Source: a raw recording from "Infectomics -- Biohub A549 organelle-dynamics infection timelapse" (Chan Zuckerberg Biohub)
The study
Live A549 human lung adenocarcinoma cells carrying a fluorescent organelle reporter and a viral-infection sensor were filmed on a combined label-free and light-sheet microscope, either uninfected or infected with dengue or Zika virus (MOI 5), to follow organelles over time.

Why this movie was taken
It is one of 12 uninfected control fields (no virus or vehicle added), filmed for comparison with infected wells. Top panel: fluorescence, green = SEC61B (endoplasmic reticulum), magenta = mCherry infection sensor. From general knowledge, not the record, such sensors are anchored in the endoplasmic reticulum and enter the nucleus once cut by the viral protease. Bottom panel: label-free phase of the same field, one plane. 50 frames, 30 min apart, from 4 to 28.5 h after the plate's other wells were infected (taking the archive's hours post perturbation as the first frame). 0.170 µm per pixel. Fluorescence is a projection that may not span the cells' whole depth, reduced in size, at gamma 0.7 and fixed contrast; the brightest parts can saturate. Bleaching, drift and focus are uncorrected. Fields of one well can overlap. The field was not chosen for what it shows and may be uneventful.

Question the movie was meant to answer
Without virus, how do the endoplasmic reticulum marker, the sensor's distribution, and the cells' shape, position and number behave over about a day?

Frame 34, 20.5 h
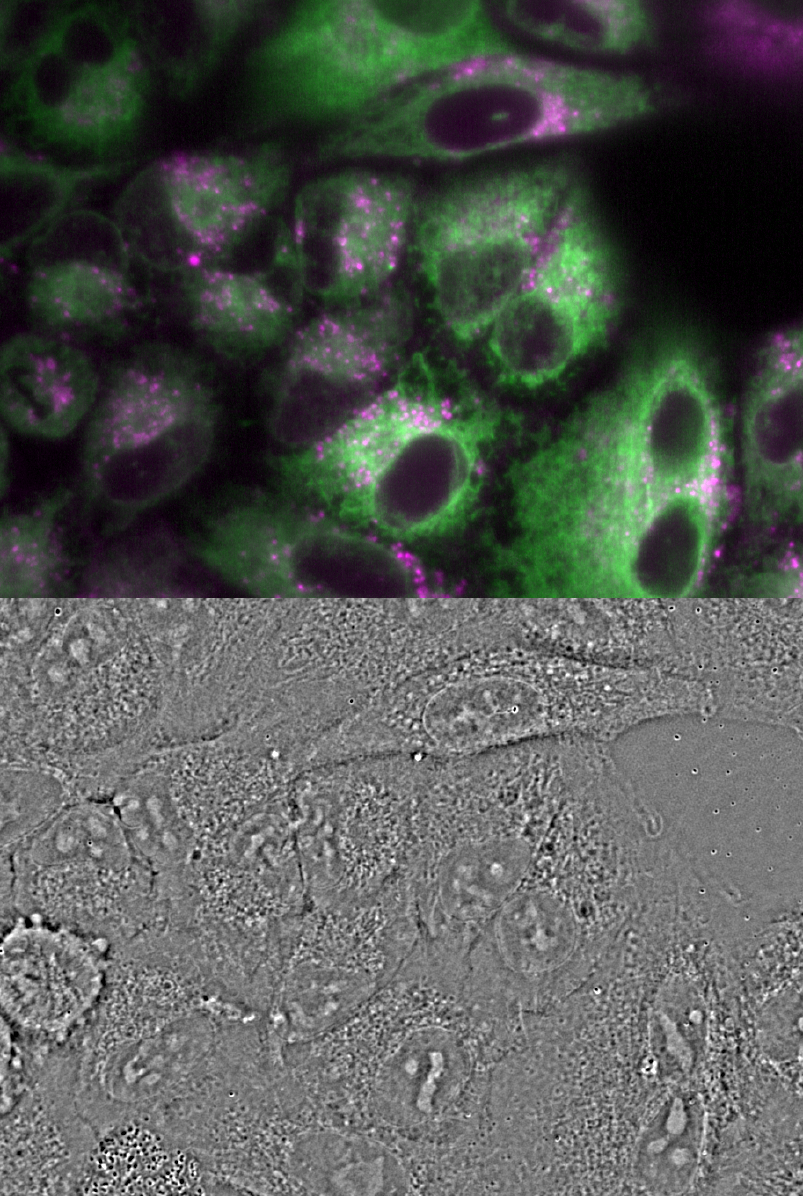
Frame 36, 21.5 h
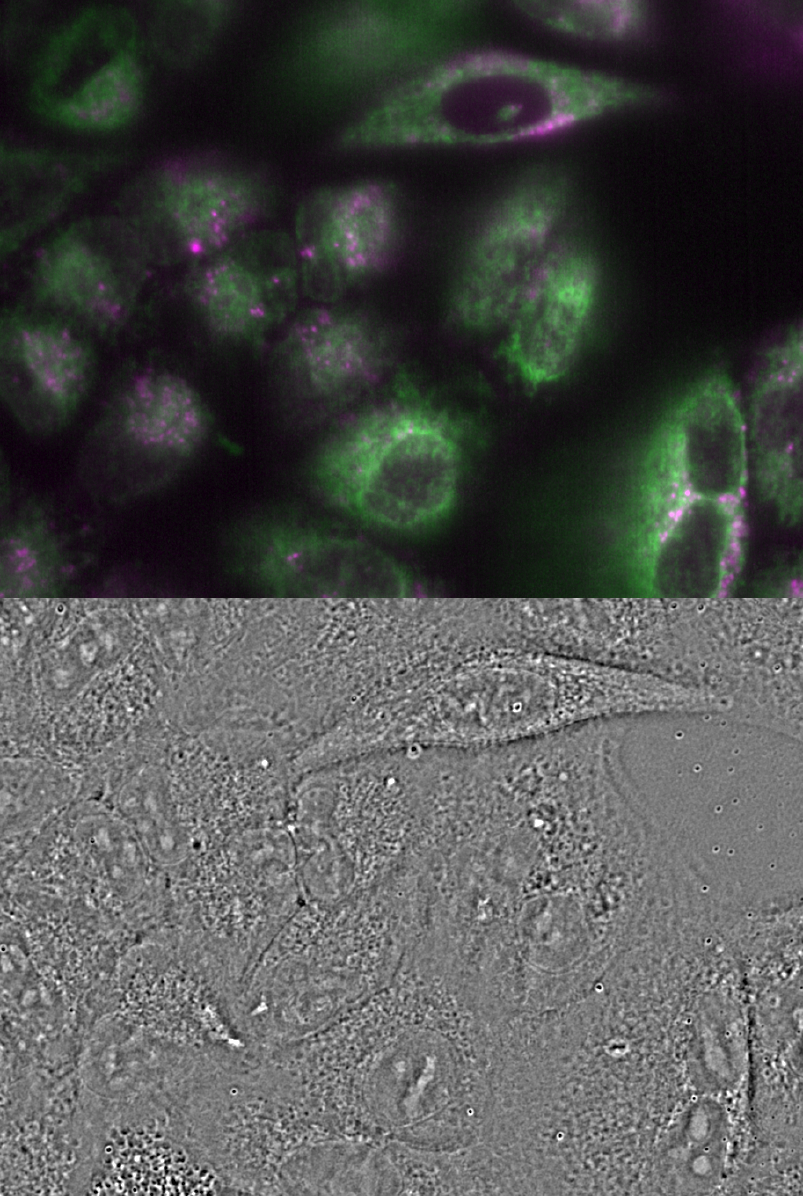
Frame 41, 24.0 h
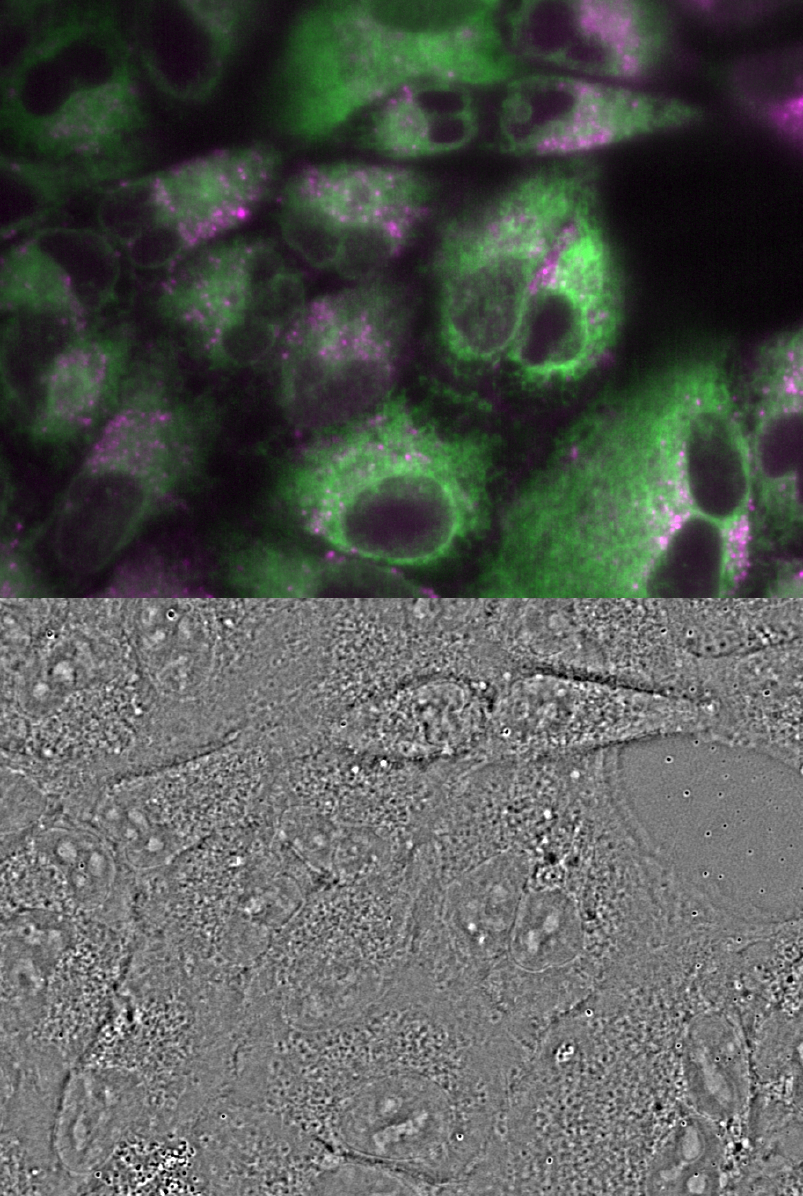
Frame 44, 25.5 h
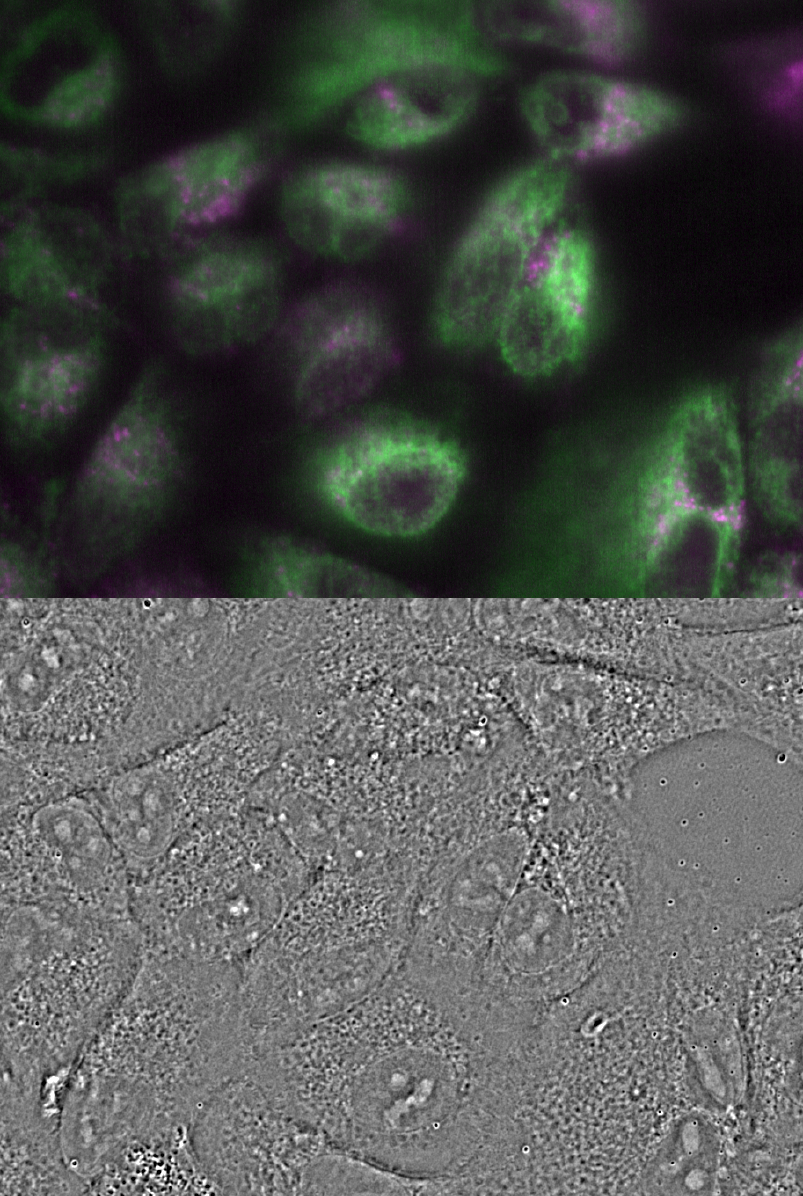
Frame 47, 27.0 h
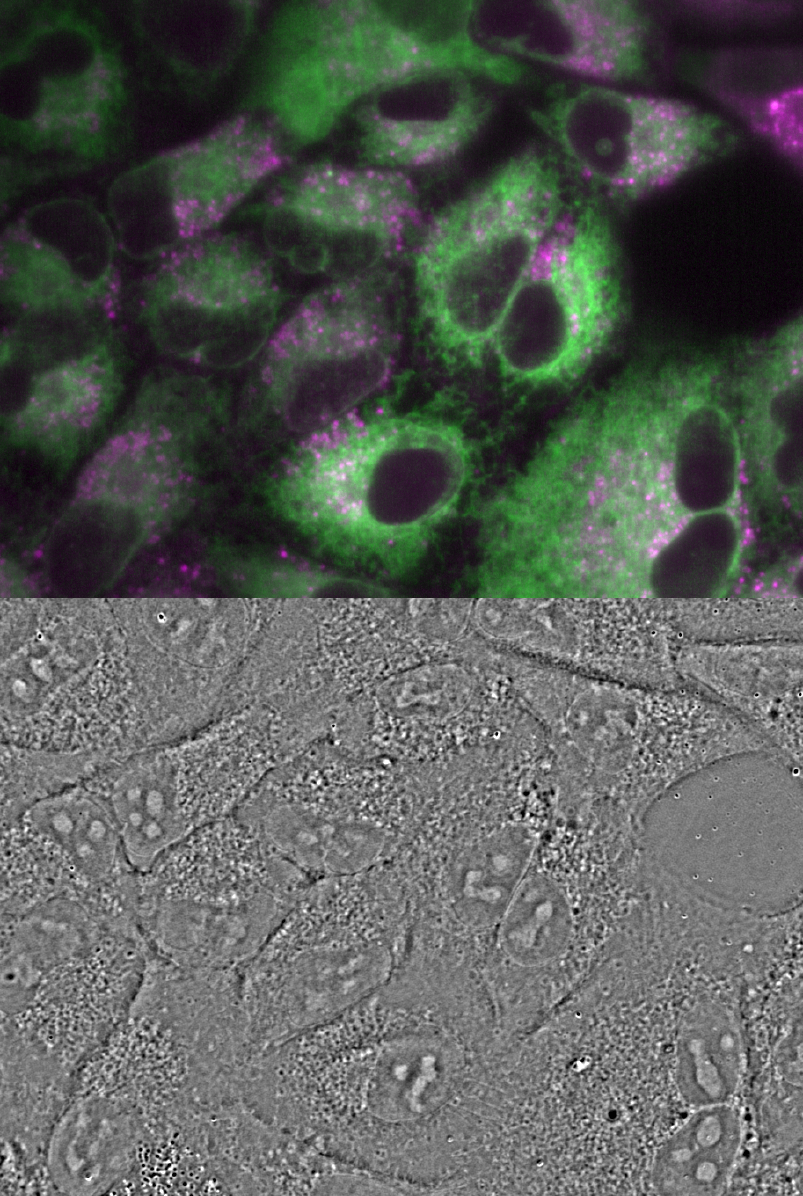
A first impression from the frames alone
The seventh division is asymmetric in shape as well as in sensor load: the mother keeps a long tail through rounding, and the daughter on that side is elongated and holds most of the puncta. Seen: at 22.0 h the refractile mother still has a long process toward the gap. At 23.5 h the gap-side daughter is tapered along that direction while its sister is still round. Earlier measurement gives the gap-side daughter about 80% of the punctate mCherry but under 60% of SEC61B. Inference: retained adhesion may carry polarity through mitosis, with lysosome-like organelles already biased to one side before cleavage. Linking inherited shape to unequal organelle inheritance would be worth testing.

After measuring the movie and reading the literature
Tailed cell's uneven division: real, but no rule
One stretched lung cancer cell divided so that the daughter on its long-tail side regained a tail and showed about 70% of the bright sensor spots, which already sat toward that side before division, but only two of five tailed cells divided this unevenly, the same as untailed cells.

The proposed link between inherited shape and unequal organelle load fails as a rule at the numbers available: 2 of 5 tailed divisions gave the tail side clearly more spots, and 2 of 5 untailed divisions were equally unequal. The decisive tests, full-depth sums and markers for lysosomes and adhesions, cannot be run on these movies.

The single event is real. An elongated A549 cell beside the gap rounds at 22.0 h with a long process toward the gap and a shorter one the other way. Half an hour later it is a rounded dumbbell, and only thin lines mark the long process. The daughter on that side becomes drop-shaped and tapers along the same line by 24.0 h. The mother therefore does not keep her tail through rounding; the daughter rebuilds one along the old track. The sister tapers the other way; at 22.5 h she is the longer one, and by 25.0 h the two are nearly equal.

In projection the gap-side daughter holds 0.67-0.79 of the spots (mean 0.725), against 0.57-0.62 of SEC61B. Before cleavage 0.66-0.70 of the spots were already on that side, though at frame 33 the ER was as skewed (0.66) and a separate spot excess shows only from frame 35. The simplest account is that an off-centre cluster was cut unevenly.

I scored ten pairs in three uninfected fields of one well. A second tailed mother in this movie behaves alike (0.70 of spots, 0.66 of SEC61B). Three in the other fields do not: 0.45, 0.51, 0.48. Position before cleavage relates weakly to share (Spearman 0.46, p=0.18), with clear exceptions: 0.74 before but 0.53 after, and 0.49 before but 0.70 after. Puncta share follows SEC61B share (0.85, p=0.002), so size explains much of it. This cell has the largest excess over SEC61B, as expected of a case picked by eye.

The projection may omit depth and focus shifts at frames 36-40, so it could have exaggerated the imbalance; six frames of excess and a less skewed ER argue against it being everything. Outlines were hand-drawn and unblinded.

The nearest paper I opened shows interphase shape instructing vesicle partitioning in endothelial cells that avoid rounding (PMC7619237); lysosomes are unequally inherited in human neural stem cells. What is left as new is one A549 example in a cell that rounds. No paper was found for these data.

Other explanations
1. Size and chance. Across 10 pairs puncta share follows SEC61B share (Spearman 0.85, p=0.002; the two share masks and depth bias). Unequal puncta (0.60 or more) occur in 2 of 5 tailed and 2 of 5 untailed pairs; mean |share-0.5| is 0.101 tailed, 0.102 untailed. Against: this cell has the largest puncta excess over SEC61B (+0.13; others -0.01 to +0.08), though it was the case picked by eye. Probability that nothing beyond size, position and chance is needed: 0.75 (overlaps the main explanation).
2. Projection/focus artefact. The projection may omit depth, and focus shifts at f36-40, so one daughter's spots may be under-counted. Against: the excess persists for six frames as the cells flatten, and ER is less skewed in the same projection. Cannot be excluded without z-stacks; 0.2 as the main cause.
3. Shape memory that directs organelles. Tail-side shares 0.72, 0.70, 0.45, 0.51, 0.48 (Wilcoxon p=0.63, n=5). Five pairs cannot exclude it; 0.08.
4. Spots newly formed in one daughter. Bias is already present in the mother and at f38; under 0.05.

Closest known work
PMC7619237 (opened, passages), the nearest: interphase morphology sets mode and symmetry of mitosis; elongated endothelial/mesenchymal-like cells can stay elongated in mitosis and partition determinants and size unequally, via Rab4 endosomes. It leaves open whether polarised interphase distribution of other organelles influences partitioning in such divisions. Same: elongated cell, vesicle bias before division, unequal daughters. Differs: our cell rounds almost fully, is A549, and its cargo is unidentified; the paper says asymmetric adhesion does not induce asymmetric division in endothelial cells that round. Left as new: one A549 example, no rule.
PMC8836802 (opened, passages): lysosomes unequally inherited in human neural stem cells; 31 of 155 LysoTracker-scored divisions had 50% or more excess in one sister (share about 0.6). Four of our 10 pairs pass a 0.6 share, by a different measure. Differs: stem cells, real lysosome markers, no tail.
PMC7614879, PMC7521479, PMC4910015, PMC6597755 (abstracts only): retraction fibres or adhesion geometry carry interphase shape into division orientation. Differ: no organelle share.
PMC1750924 (abstract only): aggresome inherited by one daughter; different cargo.
PMC3931630 (abstract only): mCherry released from a lysosomal fusion protein; bears on what the spots may be.

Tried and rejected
Tail predicts puncta share: not supported (5 tailed pairs, mean 0.57, p=0.63). Tailed divisions more unequal: no (0.101 vs 0.102). Position before cleavage predicts share: positive, not significant (p=0.18). Tail-side daughter more elongated: clearly in 3 of 5 pairs (this cell at f40-42, main f24 2.41 vs 1.08, other3 f35 1.32 vs 1.16); nearly equal in 2 (1.18 vs 1.16; 1.23 vs 1.19), and reversed in this cell at f38. Bleed-through and saturation: not the cause in this pair; other3 f28 has 1.5-4.6% saturated pixels.
Automatic detection of divisions gave too many false blobs, so pairs were chosen by eye, with unblinded hand-drawn outlines; jitter of outlines and other raters not tested. 'Tailed' was a judgement: other3 f34 has several corners and main f29, counted untailed, has pointed ends. Pairing by eye.
Not counted: main f34 and other3 f14-18 (edge or uncertain sister); other5 f1-2 (share 0.65, SEC61B 0.64, no earlier frame); other5 f22-23 (one mother appears to give three daughters).

